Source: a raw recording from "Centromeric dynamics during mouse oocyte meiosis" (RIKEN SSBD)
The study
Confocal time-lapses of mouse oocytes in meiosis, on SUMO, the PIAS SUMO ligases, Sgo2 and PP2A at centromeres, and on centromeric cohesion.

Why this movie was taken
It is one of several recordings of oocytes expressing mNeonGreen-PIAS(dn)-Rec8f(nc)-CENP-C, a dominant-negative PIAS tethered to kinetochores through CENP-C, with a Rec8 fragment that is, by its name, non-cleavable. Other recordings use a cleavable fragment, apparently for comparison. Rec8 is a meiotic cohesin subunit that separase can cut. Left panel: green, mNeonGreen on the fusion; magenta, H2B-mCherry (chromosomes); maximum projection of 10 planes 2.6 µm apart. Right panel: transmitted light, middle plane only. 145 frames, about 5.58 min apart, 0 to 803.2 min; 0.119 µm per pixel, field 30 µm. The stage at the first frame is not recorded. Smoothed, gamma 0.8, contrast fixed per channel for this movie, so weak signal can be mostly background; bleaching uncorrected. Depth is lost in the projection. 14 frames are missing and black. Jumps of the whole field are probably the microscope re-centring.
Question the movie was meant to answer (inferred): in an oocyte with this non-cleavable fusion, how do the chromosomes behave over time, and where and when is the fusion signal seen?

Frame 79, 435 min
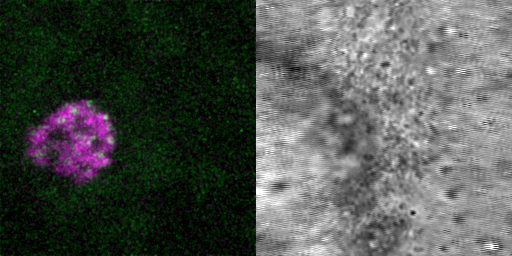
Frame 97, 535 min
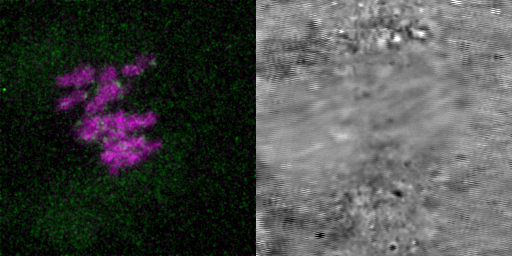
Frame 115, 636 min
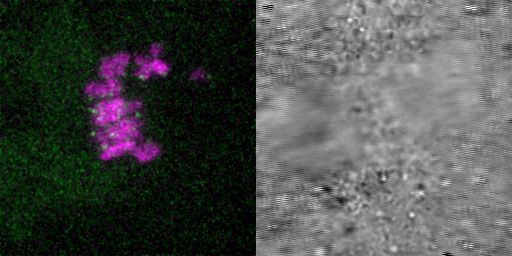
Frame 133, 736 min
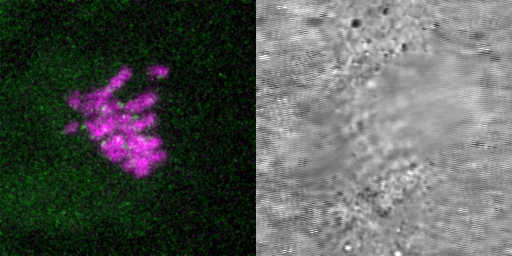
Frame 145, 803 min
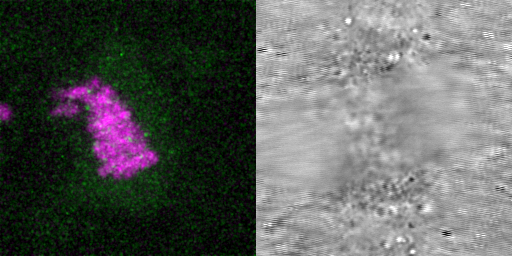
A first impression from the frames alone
Stray bodies lie on opposite sides of the meiosis II plate at the same time, as a prematurely separated sister pair might. Frames show small bodies, about 1.5-2 µm across, beyond both faces of the plate at 569, 731 and 753 min, and beyond one face at other times. The two sides often differ in brightness: one is ghost-like at 664-686 min, the other bright at 708-775 min. Established: when centromeric Rec8 is lost early, single chromatids scatter toward either pole in meiosis II. Inference: opposite strays could be the two halves of one dyad, so centromeric protection may have failed for one or a few chromosomes while most dyads held. Alternatives are unaligned whole dyads seen end-on, acentric fragments from light damage, or bodies partly outside the imaged slices. One recording of the cleavable fusion also has strays, so the cause cannot be assigned to the non-cleavable fusion.

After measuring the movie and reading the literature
Small stray chromosome bodies flank the egg's plate
In one mouse egg, small chromosome bodies wander off both sides of the otherwise assembled meiosis II plate; they are probably sister chromatids that came apart too early, but whether opposite bodies are partners is not shown, and a flattened image cannot fully exclude whole chromosomes seen end-on.

After anaphase I a mouse oocyte must keep sister chromatids joined at the centromere until meiosis II. Two limits come first. Nothing in this file counts centromeres or gives true H2B content per body. And the one test of whether opposite strays belong together came out against it.

What is seen is firm, in one oocyte. The plate forms from elongated dyads, and small bodies are detached from it in 40 of 47 frames, on both sides at once in 11. They stand at least 31 SD above background, and compact interkinesis chromatin gives none. The position recording L2 lost its own oocyte and drifted onto this spindle, so its last 20 frames are second exposures. They show the strays as well. This rules out noise, but it is not another oocyte.

Do the two sides hold two halves of one dyad? Given how often each side has a body, 13.6 frames with both would be expected by chance; 11 were seen, and distances on the two sides do not rise together. Some frames have three bodies or two on one side. The title's sister pair is therefore possible but unsupported.

Are they single chromatids? Probably. In 51 of 54 cases a body carries at most 0.75 of an average dyad's share of H2B, while dyad-like bodies isolated earlier in this movie carry 1.04-1.47. The bright body stays compact for over an hour. L30, whose set looks largely split, gives similar small bodies. But a simulated maximum projection gives an end-on dyad about the same signal as a single chromatid, and at frame 142 one body is two-lobed with 0.98 units. That may be two chromatids touching or a dyad turning. I put chromatids at about 65% and whole dyads at about 20%. Fragments remain possible for the faintest bodies, which may also just fall between planes.

Small bodies also occur in 3 of 4 other oocytes: two non-cleavable (L10, L26) and one cleavable (L30). The cleavable L21 has none in 14 frames. Cause is untested: there is no uninjected control, and the strays cannot be assigned to the non-cleavable fusion.

The biology is expected. The probable source, Ding et al. 2018, could not be read, but a later paper cites it for PIAS being needed to keep pericentromeric cohesin after anaphase I. The nearest opened paper, PMC12618256, shows up to four single chromatids scattering in live eggs after Rec8 loss. What remains is a plausible, incomplete example of a known phenotype.

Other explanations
1. Whole unaligned dyads seen end-on or between planes: about 20%. For: simulated content overlaps; frame 142; real stray dyads exist at 93-95 and in L21. Against: the right body would have to stay end-on for over an hour.
2. Acentric fragments or light damage: about 10% for the main bodies, more for the faintest. For: left median only 0.28. Against: the left body reaches 0.55 near the plate, and L21 shows no small body in 9 body-frames (short window, weak).
3. Bodies between planes or partly outside the stack: likely contributes to the ghost-like look (simulated single body varies 0.21-0.74), but cannot create bodies.
4. Opposite strays are two halves of one dyad: about 15%. Positions allow it; chance-level co-occurrence, no distance correlation, third bodies and same-side pairs speak against it. Projection gaps could hide a weak association.
5. Noise, compression or splice: excluded by SNR of at least 31 and the L2 exposures.
Rivals 3 and 4 overlap with others, so the figures do not add to 100%.

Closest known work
Nearest opened: PMC12618256 (passages opened). Same: up to four prematurely separated single chromatids per mouse egg, scattering in live H2B imaging. Differs: Rec8 degradation in metaphase II, followed in 3D.
PMC9858517 (passages opened). Same: partial Rec8 loss, chromatids dispersing and often realigning. Differs: Trim-Away and actin; centromeres counted.
PMC12436617 (passages opened). Single chromatids when separase stays active; cites Ding 2018 for PIAS.
PMC8629431 (passages opened). Single chromatids after meiosis I when centromeric Rec8 is cleaved.
Ding et al. 2018: not opened, no PMC text found; same perturbation family.
Left as new: nothing established, only an apparently partial example in one oocyte with tethered dominant-negative PIAS.

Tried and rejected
My first claim that no stray reached dyad content was partly circular, because bodies over 400 pixels had been left out; rerun without the cap. My argument that an end-on dyad would look brighter was wrong for a maximum projection and is withdrawn (simulation). Sister pairing through opposite-side co-occurrence and distance correlation: no support. L2 as a replicate: rejected, same oocyte. Green foci per stray: too close to background. Watching a dyad split between 95 and 103: not possible through the plate, frame 96 is black. Cleavable against non-cleavable: two and three oocytes, overlapping phenotypes, no control. H2B compared across time: rejected, total rises from about 480 to 780, so I normalised per frame; the crowded plate is under-counted in projection, which inflates every body's share.

